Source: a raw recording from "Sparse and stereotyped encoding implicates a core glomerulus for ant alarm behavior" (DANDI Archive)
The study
The authors image odour-evoked calcium signals in the antennal lobe, the brain's first smell centre, of living clonal raider ants (Ooceraea biroi). They ask how alarm pheromones are represented across glomeruli and how alike this is between individuals.

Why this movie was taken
It is one of many recordings in which an ant receives an alarm pheromone, a general odorant or paraffin oil (negative control); nobody chose it for what it shows. Here a worker 98-104 days into adulthood received 12% 4-methyl-3-heptanone, an alarm pheromone, from 2.3 to 7.3 s. Transgenic GCaMP6s in olfactory sensory neuron axons brightens as calcium rises. Right antennal lobe; up is lateral, right is anterior, though the picture may be rotated or mirrored. Two-photon, 0.83 volumes per second, 40 frames, 0 to 47.18 s; 0.385 µm per pixel. Left: fluorescence, maximum projection of 8 of 33 planes (35-140 µm deep, 15 µm apart), dim planes brightened. Right: largest dF/F among those planes against the first two volumes, black (0% or less) to white (+192%); falls are hidden, and tissue movement or depth drift can cause speckle, patches or bright edges. Sideways shifts were corrected per plane; bleaching was not. Depth is lost in projection.

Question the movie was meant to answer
Does fluorescence in the antennal lobe change around the odour, and if so where, when and for how long?

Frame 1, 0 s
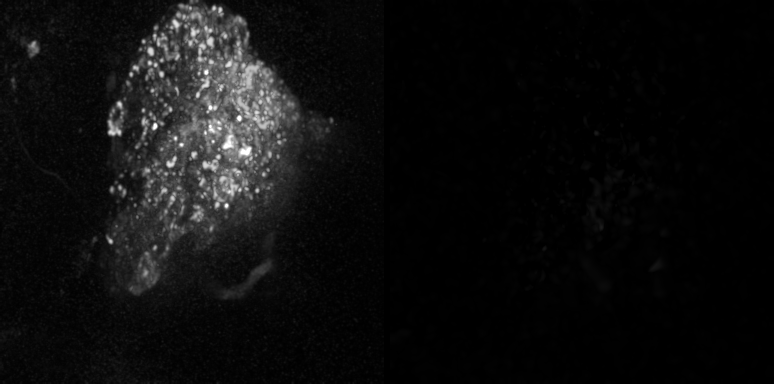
The olfactory sensory neurons of this worker have their cell bodies out in the antenna, and the lobe filmed here is where their GCaMP6s-filled axons end. In insects generally, neurons that share a receptor converge on the same glomerulus, a knot of synapses where they pass their signal to projection neurons and local interneurons. Clonal raider ants have about 500 glomeruli, so an odour could be encoded by which few of many small compartments become active. When odorant opens receptor channels, spikes travel to the terminals, calcium enters and GCaMP6s brightens; the postsynaptic cells carry no label and stay unseen. The experiment will ask which terminals respond to 4-methyl-3-heptanone, and for how long.

No odour has arrived yet, and the terminals are at rest. Baseline GCaMP6s fluorescence outlines the whole lobe, while the dF/F map is almost empty, with only faint traces in the central part. That emptiness is partly built in, since this volume is half of its own reference. The many bright puncta therefore do not mark evoked activity; they are probably dense axon swellings, accumulated indicator or autofluorescent granules. With planes overlaid, individual glomerular borders are hard to make out.

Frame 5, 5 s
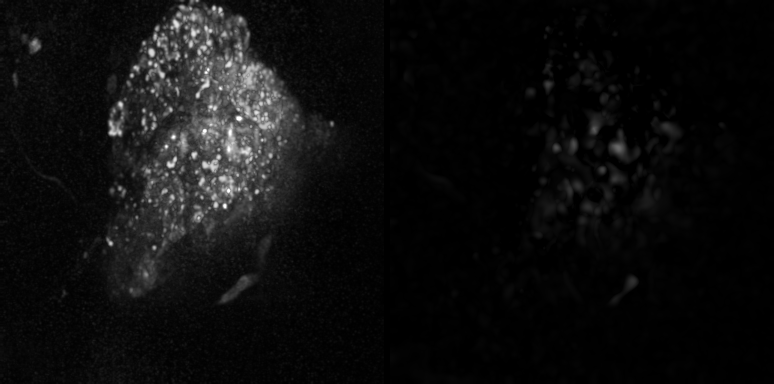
The brain has probably shifted in depth about 3 s into the odour, so whether the sensory terminals are responding can't be read cleanly yet. In the first two volumes after onset, at 2 and 4 s, the lobe looks much as it did at rest, and its faint dF/F flecks barely exceed those seen before odour. At 5 s patches rise across the central lobe and scatter toward its upper end, but the anatomy changes with them: the two brightest central clumps fade while an elongated streak appears beside them, and the knot at the lobe's narrow lower tip blurs. The band outside the lobe also changes shape and gives its own dF/F signal, as it did before odour. Calcium entry alone would brighten terminals in place.

Small movements were therefore already present before the pheromone, and the larger shift at 5 s need not be a reaction to it; muscle or gut activity in the living ant could cause both, but that is a guess. A real glomerular response may lie within the broader central patches; it would have to persist once the tissue settles.

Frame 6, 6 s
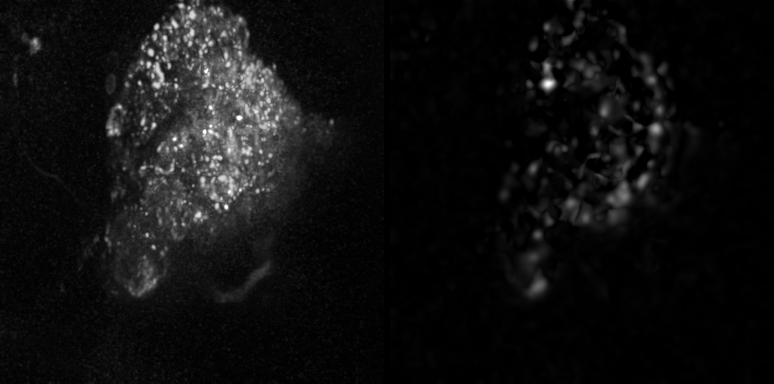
The brain is still moving while the odour flows, and this movement, more than calcium, probably explains most of the new signal. The central patches seen at 5 s have largely gone, and others have appeared along the lobe's anterior and lower margins, with one intense spot near its upper posterior edge. With odour still present, glomerular terminals could adapt, but GCaMP6s usually lets go of its signal over a second or more, so such a wholesale exchange of sites within 1.2 s is unlikely to be neural.

The anatomy agrees: the lower tip now appears as a rounded compartment with a bright rim, puncta rearrange in the centre, and the band outside the lobe becomes a thin curve. Different tissue is probably entering the imaged planes. The thin arcs beside dark gaps in dF/F also suggest displaced edges. The broader patches along the lower margin could still include odour-driven terminals, but that is unproven.

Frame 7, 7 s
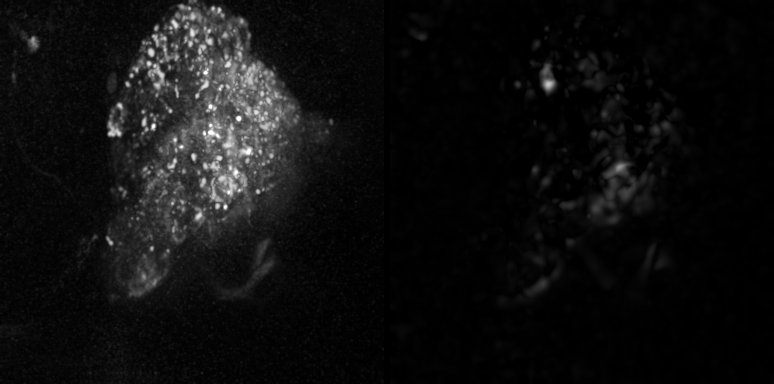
The brain moves partway back, and the lower central lobe now gives the clearest candidate for a terminal response, just as the odour is about to end. dF/F along the anterior margin falls by about two-thirds within one volume, quicker than GCaMP6s would usually allow, which supports the earlier reading that displaced tissue produced it. Movement has not stopped: the band outside the lobe now looks forked, and it, the rim of the lower tip and a fleck well outside the lobe all give dF/F signal.

The lower central signal does the opposite. It gathers into a cluster over a rounded, bright-rimmed structure, possibly a glomerulus, and has climbed from about 16% at 5 s to 30% and now 49%, while the displaced signal rose and fell. Calcium building up in odour-driven axons would do this, although the cluster's changing shape shows that tissue position still contributes. The upper posterior spot stays in place but dims somewhat as the margins do, so a change in depth explains it at least as well.

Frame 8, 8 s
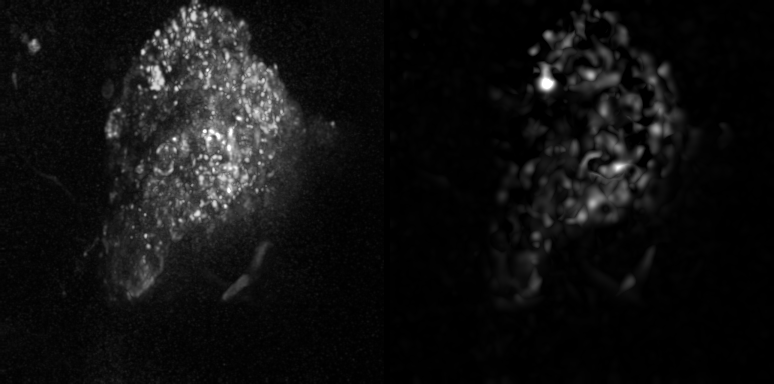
The brain has moved again, beyond its 6 s displacement, so the rise across most of the lobe about 1 s after odour offset probably reflects displaced tissue more than a late wave of calcium. The bright-rimmed structure in the lower centre is no longer distinct, a rounded compartment stands out at the anterior margin, and the band outside the lobe has become a rod. Arcs beside dark gaps now fill dF/F, as displaced edges would.

Two sites do persist. The brightest bar of the lower central cluster keeps its place and rises again, to about 77%, so it has climbed steadily since 5 s through displacement, partial return and renewed displacement. That steadiness suggests calcium building up in terminals, although the present shift may add to it. The upper posterior spot, slightly dimmer at 7 s, now more than doubles. It coincides with a tight clump of bright granules that has become more distinct, so a bright structure entering the imaged planes explains at least part of its rise.

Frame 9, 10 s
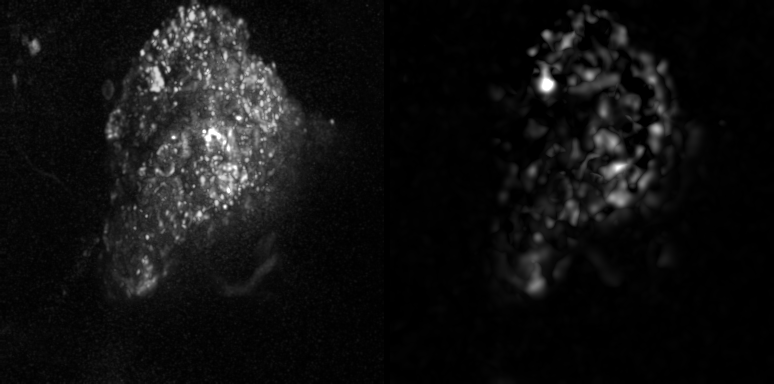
The brain is moving less than in earlier intervals but has not returned to its resting depth, so much of the pattern about 2.4 s after odour offset probably reflects tissue held in a displaced position. The upper posterior spot, the lower central bar and a spot on the anterior margin stay in place, whereas earlier patches were exchanged wholesale within one volume. Movement continues near the lobe's lower end: puncta replace the rim of the lower tip as its dF/F rises, and the band outside the lobe becomes a faint curve.

The bar rises further, to about 88%, and a broad patch just above it brightens from about 42% to 73%, where a bright clump of terminals has gained intensity. Brightening after offset does not exclude an odour response: in a second recording of this ant with the same odour and dose, both sites also brighten at 7-10 s, while the rest of the lobe is nearly quiet. Calcium in two groups of terminals is therefore a good explanation here, with displacement adding to it.

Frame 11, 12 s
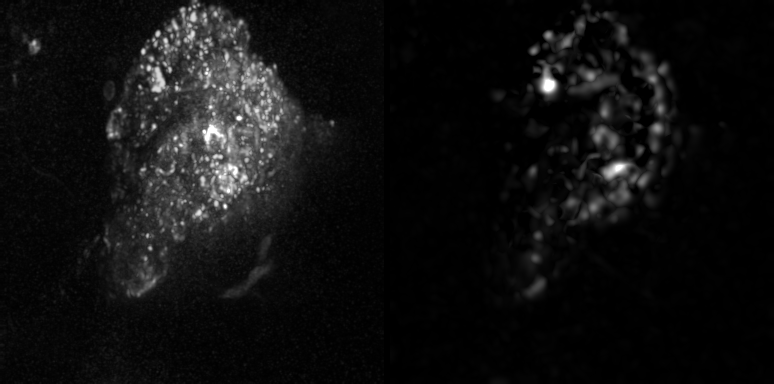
The tissue is now steadier and the lower lobe is probably moving back toward its resting depth, while the brightest sites keep their signal almost 5 s after the odour ended. dF/F falls through the lower tip and disappears around the band outside the lobe. Both structures also change shape, with the tip regaining its bright rim and the band becoming a rod, so their fading probably reflects tissue moving back rather than calcium being cleared from terminals.

The lower central bar brightens and broadens to its peak, about 117%, by 11 s, then nearly holds. Meanwhile patches around it dim, the one just above it into a ring. Sensory axons still driven by lingering odorant could keep calcium high at the bar. In carpenter ant projection neurons some odour responses peak after offset, return over seconds or keep a prolonged tonic part (PMC2841603), so the duration alone does not argue against calcium. The upper posterior spot barely changes and still coincides with its granule clump, so for it a bright structure held at a new depth remains at least as likely.

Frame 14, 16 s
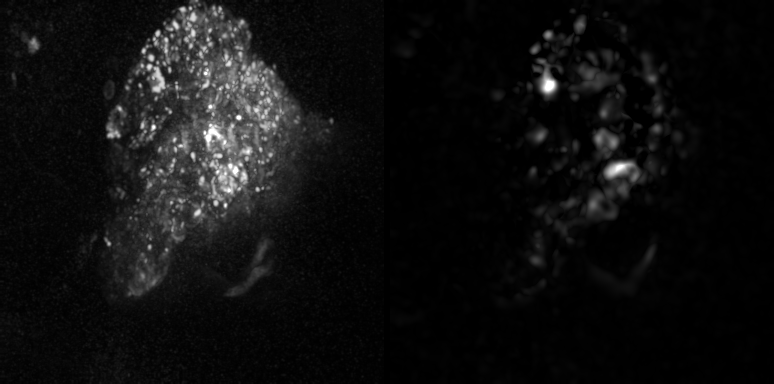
The lower lobe has shifted in depth again, yet the two persistent sites hold their signal almost 9 s after odour offset. Little changes until 13 s; then the band outside the lobe gains a faint second arm and regains dF/F, and by 16 s a new patch appears at the posterior margin. The chain of spots along the anterior margin loses about half its signal between 15 and 16 s. Calcium clearance could dim those terminals, but the simultaneous movement makes tissue leaving the imaged planes at least as likely.

The upper posterior spot barely changes. The lower central bar now curves into an arc over the rounded structure, whose bright rim is distinct again, as at 7 s. In honeybees, sensory axons end mainly in the outer layer of glomeruli, so an arc could mark active terminals around one glomerulus. A displaced rim could look the same, but the arc keeps about 105% while the anterior margin halves. It therefore does not follow the displaced signal, which favours lasting calcium there.

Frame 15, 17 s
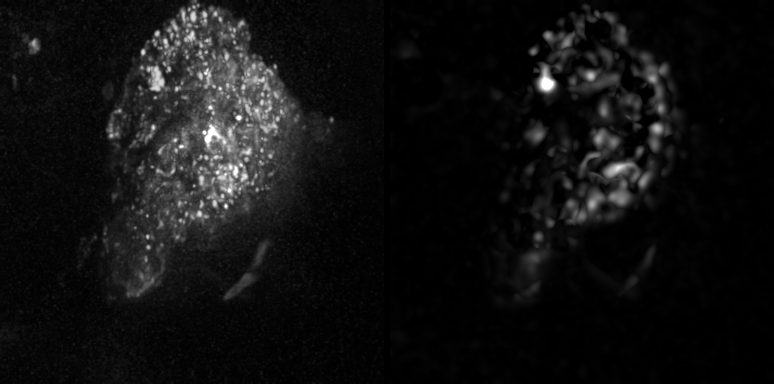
The brain has shifted in depth again, so the new signal across the lobe almost 10 s after odour offset is probably displaced tissue, not a second wave of calcium. Within one volume, dF/F rises along the anterior and lower margins, at the upper end and in the lower tip. The anatomy changes with it: curved outlines appear in the lower posterior lobe and the band outside straightens into a rod. Thin arcs beside dark gaps, a rod-shaped band and a less distinct lower central rim also marked the 8 s rise. Their return without a new odour pulse strengthens the movement reading of that earlier rise.

The upper posterior spot stays bright, still beside its granule clump. The lower central arc dims slightly but keeps its shape although the rim beneath it is less distinct, which slightly weakens the idea that it is merely that displaced rim. Lingering calcium there remains possible, but unproven.

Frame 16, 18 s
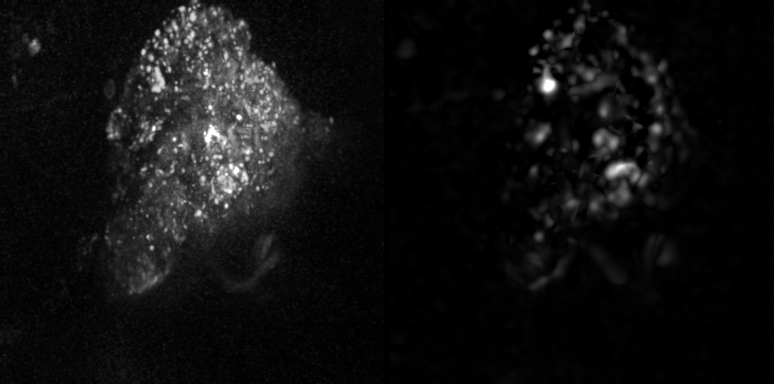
The brain has probably moved back toward the depth it held before the 17 s shift, undoing most of that rise within one volume. dF/F falls together along the anterior and lower margins and in the lower tip, and the thin arcs vanish, faster than GCaMP6s would usually allow. The band outside the lobe becomes a two-armed hook with its own dF/F, and the bright-rimmed structure in the lower centre is distinct again. Such a reversible exchange supports movement rather than a second wave of calcium.

The lower central arc brightens only slightly, along the upper edge of that rim. Since 13 s it has stayed between about 91 and 105%, while the anterior margin's signal has halved and doubled, so the arc does not simply follow tissue depth. Sustained calcium in its terminals is the simpler reading, almost 11 s after odour offset. The upper posterior spot holds and the paired patch above the arc persists, but a displaced granule clump could still explain the spot.

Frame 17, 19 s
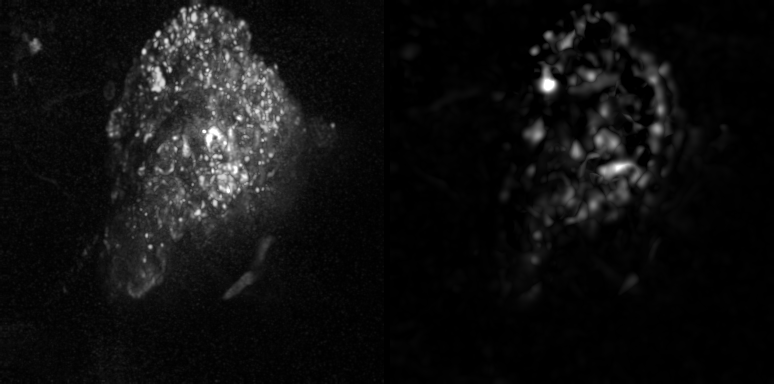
The lower lobe has probably swung back toward the depth it held at 17 s, so the brain seems to be rocking between positions almost 12 s after odour offset rather than settling. The band outside the lobe straightens into a rod again, curved outlines return in the lower posterior lobe, and thin dF/F arcs reappear there. A small patch also appears just posterior to the paired central patch, beside these new outlines, so it is more likely tissue entering the imaged planes than newly active terminals.

The lower central arc narrows into a bar and stays bright, near 94%, although the rim beneath it is less distinct. Its shape changes with the tissue while its strength does not, as expected if calcium stays raised in those terminals. The upper posterior spot and its granule clump barely change, perhaps because that region moves less. A lasting displacement on top of the rocking could hold the spot steady without any calcium signal.

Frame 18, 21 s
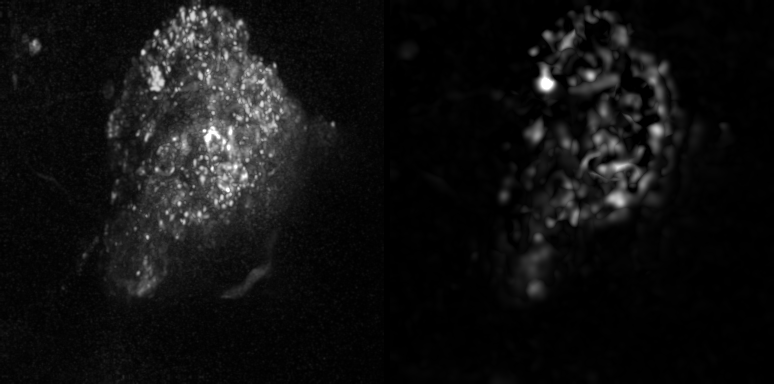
The brain has shifted again rather than returning to either recent position, and dF/F across the lobe reaches its highest level so far, about 13 s after odour offset; without a new odour pulse this is best explained by displaced tissue. In the lower tip, puncta replace the bright rim as dF/F rises, the same pairing seen at 10 s, while the band outside the lobe bends and loses most of its dF/F. The patch noted at 19 s beside the paired central patch has already given way to fainter spots, too fast an exchange for GCaMP6s to be likely.

The lower central bar thins and dims from about 94% to 77%, its first marked fall since 16 s. Calcium clearance from sensory terminals could contribute, but a thin arc strengthens just posterior to the bar and a patch on the lower margin brightens within the same volume, so the bar's tissue has probably also moved partly out of the imaged planes. The upper posterior spot persists beside its granule clump.

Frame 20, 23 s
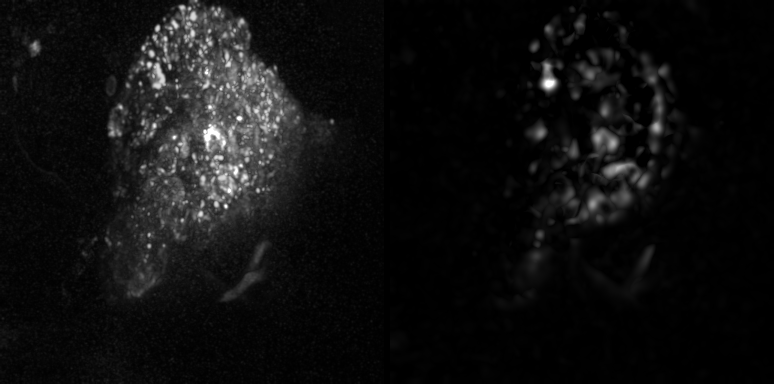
The brain has probably swung back to a less displaced position, so most of the signal almost 16 s after odour offset still follows tissue position. The lobe's broad pattern changes little until 22 s. Then, within one volume, the thin arc posterior to the bar disappears, dF/F at the lobe's upper end and in the lower tip fades, and the tip's puncta give way to a rim. The band outside the lobe regains a two-armed dF/F outline, as at 18 s.

The lower central bar dims to about 58% by 22 s, then broadens into an arc again but recovers only to about 67%. The small rebound shows that movement contributed to the fall, yet in a similarly displaced position at 16 s the same site stood at about 105%. A net loss of this kind fits calcium slowly clearing from its terminals. The paired patch above it strengthens over its bright clump. The upper posterior spot loses about 30% with the lobe's displaced signal and remains beside its granule clump, so its fall looks like movement.

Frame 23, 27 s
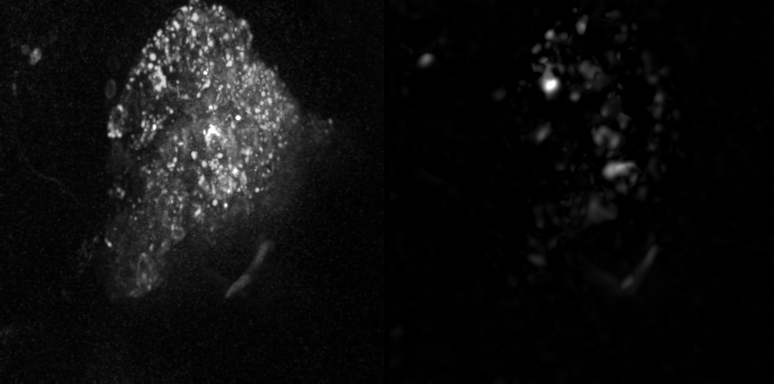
The brain has probably moved closer to its resting depth, clearing much of the displaced-tissue signal almost 20 s after odour offset. The lobe changes modestly until 25 s; then, within one volume, dF/F falls together along the anterior margin, the lower margin and much of the centre, faster than GCaMP6s would usually allow. The lower tip changes with it, showing a narrow loop in place of its broad rim. The return is incomplete: the band outside the lobe, now a single rod, still gives dF/F, and a clump well outside the lobe has gained signal since 25 s.

The lower central arc, now a more compact bar, survives this clearing unchanged at about 59%, although that is only half its 11 s peak. It therefore doesn't follow the displacement behind the rest of the pattern, and slowly falling calcium in its terminals is the better explanation. The upper posterior spot also remains, but it brightens at 25 s and dims at 27 s along with the rest of the lobe, so a shift of bright structures still contributes to it.

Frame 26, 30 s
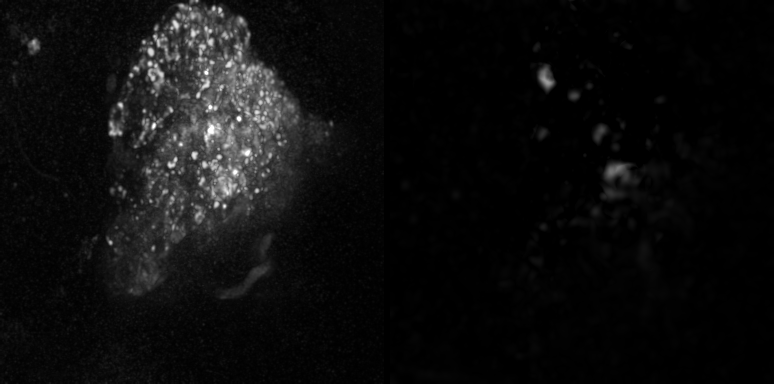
The brain is probably still rocking, now passing closest to its resting depth since 4 s, and this leaves only a few focal signals almost 23 s after odour offset. Scattered dF/F fades at 28 s, partly returns at 29 s, then largely vanishes by 30 s. The band outside the lobe follows the same rhythm, losing its dF/F at 28 and 30 s, when it bends into two arms, and regaining some at 29 s. Calcium clearance or bleaching would not reverse like this.

The upper posterior spot loses about 40% within the last volume as its granule clump becomes less distinct, so this fall looks like displacement. The lower central bar loses only about 10%, to 52%, and spreads partway around the rounded structure beneath it. With the lobe near its resting position and the displaced signal almost gone, this is the clearest view yet of what remains. Terminals of one glomerulus retaining calcium would explain it best, although a residual shift of that structure is not excluded.

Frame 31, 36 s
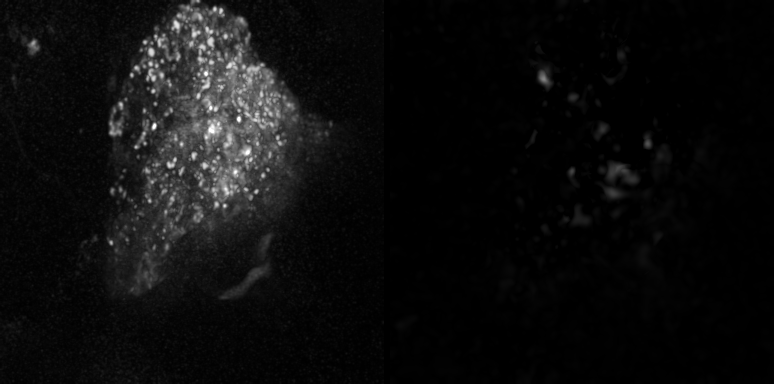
The lobe stays near the position it held at 30 s, rocking slightly away and back, while the two persistent sites weaken almost 29 s after odour offset. The band outside the lobe splits into two pieces by 33 s, becomes a V with strong dF/F at 35 s, then regains its 30 s shape and loses that signal by 36 s. Patches in the lower central lobe build and fall with it, so displaced tissue explains them better than a new calcium rise.

Because the lobe's own puncta match well between 30 and 36 s, the remaining losses are more informative. The lower central bar falls from about 52% to 31%, early in the interval, and breaks into a partial ring around the rounded structure; the upper posterior spot falls from about 48% to 24%. Mean lobe fluorescence drops by only about 1%, so bleaching cannot account for this. Slow calcium clearance from sensory terminals fits, at least for the bar. Granules near the upper spot have rearranged, and a small spot on the anterior margin has appeared and stayed since 33 s, so local displacement remains possible.

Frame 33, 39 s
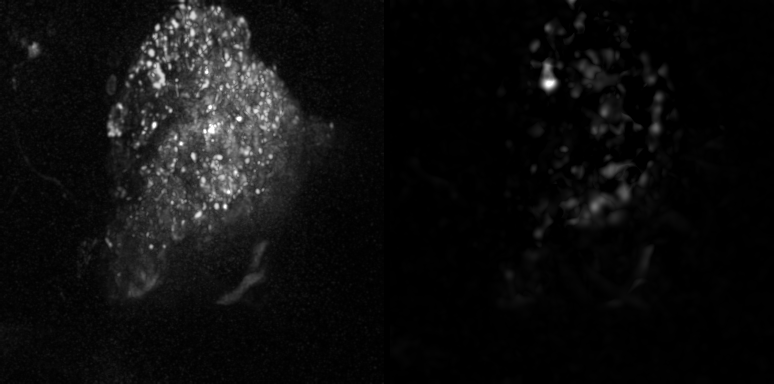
The brain has shifted in depth again by 39 s, so the new signal across most of the lobe, about 31 s after odour offset, is probably displaced tissue rather than renewed sensory activity. At 38 s the changes are still small: the partial ring in the lower centre dims, and the band outside the lobe becomes a rod with strong dF/F. Then, within one volume, dF/F rises at the upper end and along the anterior and lower margins, and the lower tip becomes a rounded, bright-rimmed compartment. This resembles the 6 s pattern but comes without odour, which further weakens an odour reading of that broad pattern.

The upper posterior spot flares as its granule clump reappears as a ring, and its peak sits slightly more medially. It becomes at least as bright as at 6 s, so in this position displaced structures alone can produce it, and much of its earlier fading was probably displacement. The band is again close to its 36 s shape while the lobe differs greatly, so the band is a poor guide to lobe depth.

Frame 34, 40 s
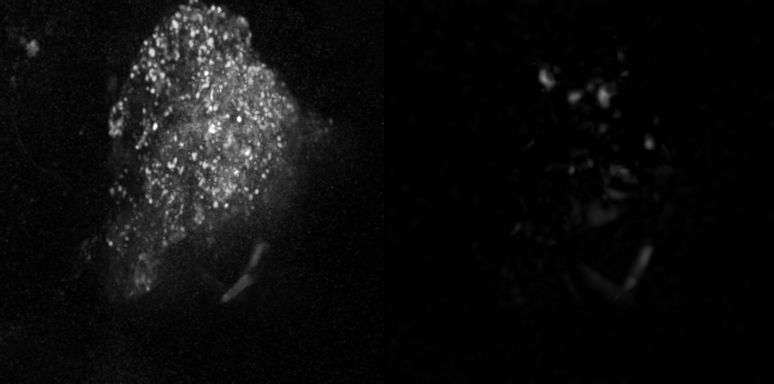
The brain has probably swung back toward its resting depth, clearing most of the 39 s rise within one volume, almost 33 s after odour offset. dF/F falls together at the upper end, through the lower margin and along most of the anterior margin, where one spot remains. The lower tip changes from a bright-rimmed compartment to a narrow loop with puncta, as it did during the similar clearing at 27 s. So fast and broad a fall is hard to explain by calcium leaving GCaMP6s.

The two persistent sites are caught up in the same movement. The upper posterior spot dims to a crescent as its granule ring disappears, and signal at the lower central bar's site breaks into faint strips. Meanwhile two compact patches strengthen in the upper central lobe without a new odour pulse. Spontaneous sensory firing could brighten terminals there, but with bright puncta rearranging across the lobe, displaced structures are more likely.

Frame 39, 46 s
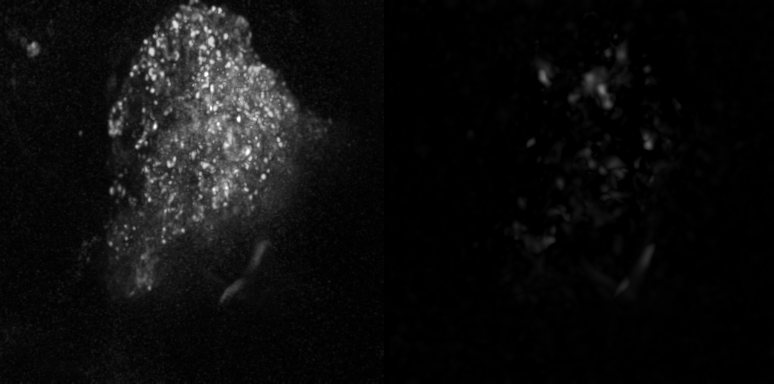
The brain is rocking over a smaller range, and almost 39 s after odour offset only a weak remnant is left where the sensory terminals had seemed to respond. The lower tip keeps its narrow loop, while the band outside the lobe still moves: its dF/F strengthens at 41 s, breaks into faint pieces at 44 s, then returns as an open V by 45 s. Faint flecks in the lower lobe reshuffle between volumes, as shifting granules would.

The two upper central patches brighten further at 41 s, then stay in place and dim slightly, even as the band shifts. Spontaneous sensory firing could do this, but so could a local, lasting displacement. The lower central bar, the best candidate after odour, is now only scattered fragments at about 10-17%, against about 117% at 11 s. Mean lobe fluorescence has been level since 30 s, so bleaching did not cause its late loss; movement made the loss irregular, but slow calcium clearance best explains its overall course.

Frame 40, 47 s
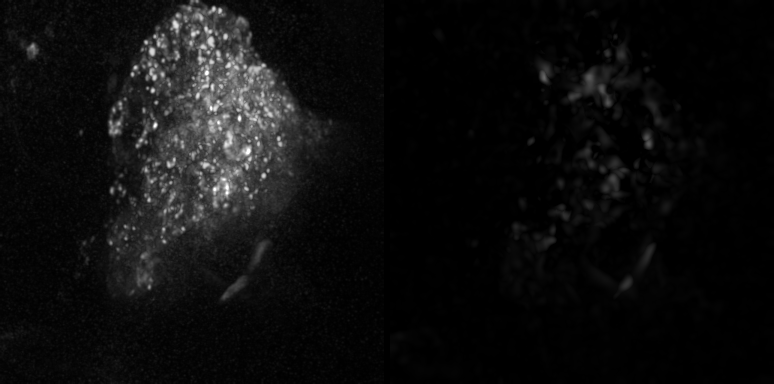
The lobe changes only slightly in this last volume, almost 40 s after odour offset, and the sensory terminals give no clear new response. The band outside the lobe and the narrow loop in the lower tip nearly hold their shape, so this is a comparatively still pair of volumes. Even so, dF/F rises faintly through the lower centre, most clearly over a bright clump of terminals, and a weak strip appears along the upper anterior part. Spontaneous sensory firing could do this, but puncta soften slightly and faint signal also appears outside the lobe, so a small depth drift is more likely. The two upper central patches stay in place.

The recording therefore ends without the tissue fully regaining its resting pattern. The largest swings followed movement and recurred without odour, but the lower central bar rose from 5 to 11 s and then declined without following them. A second recording of this ant with the same odour and dose brightens the bar and the patch above it at the same times, so a slow terminal response there is likely. Its exact duration stays uncertain.

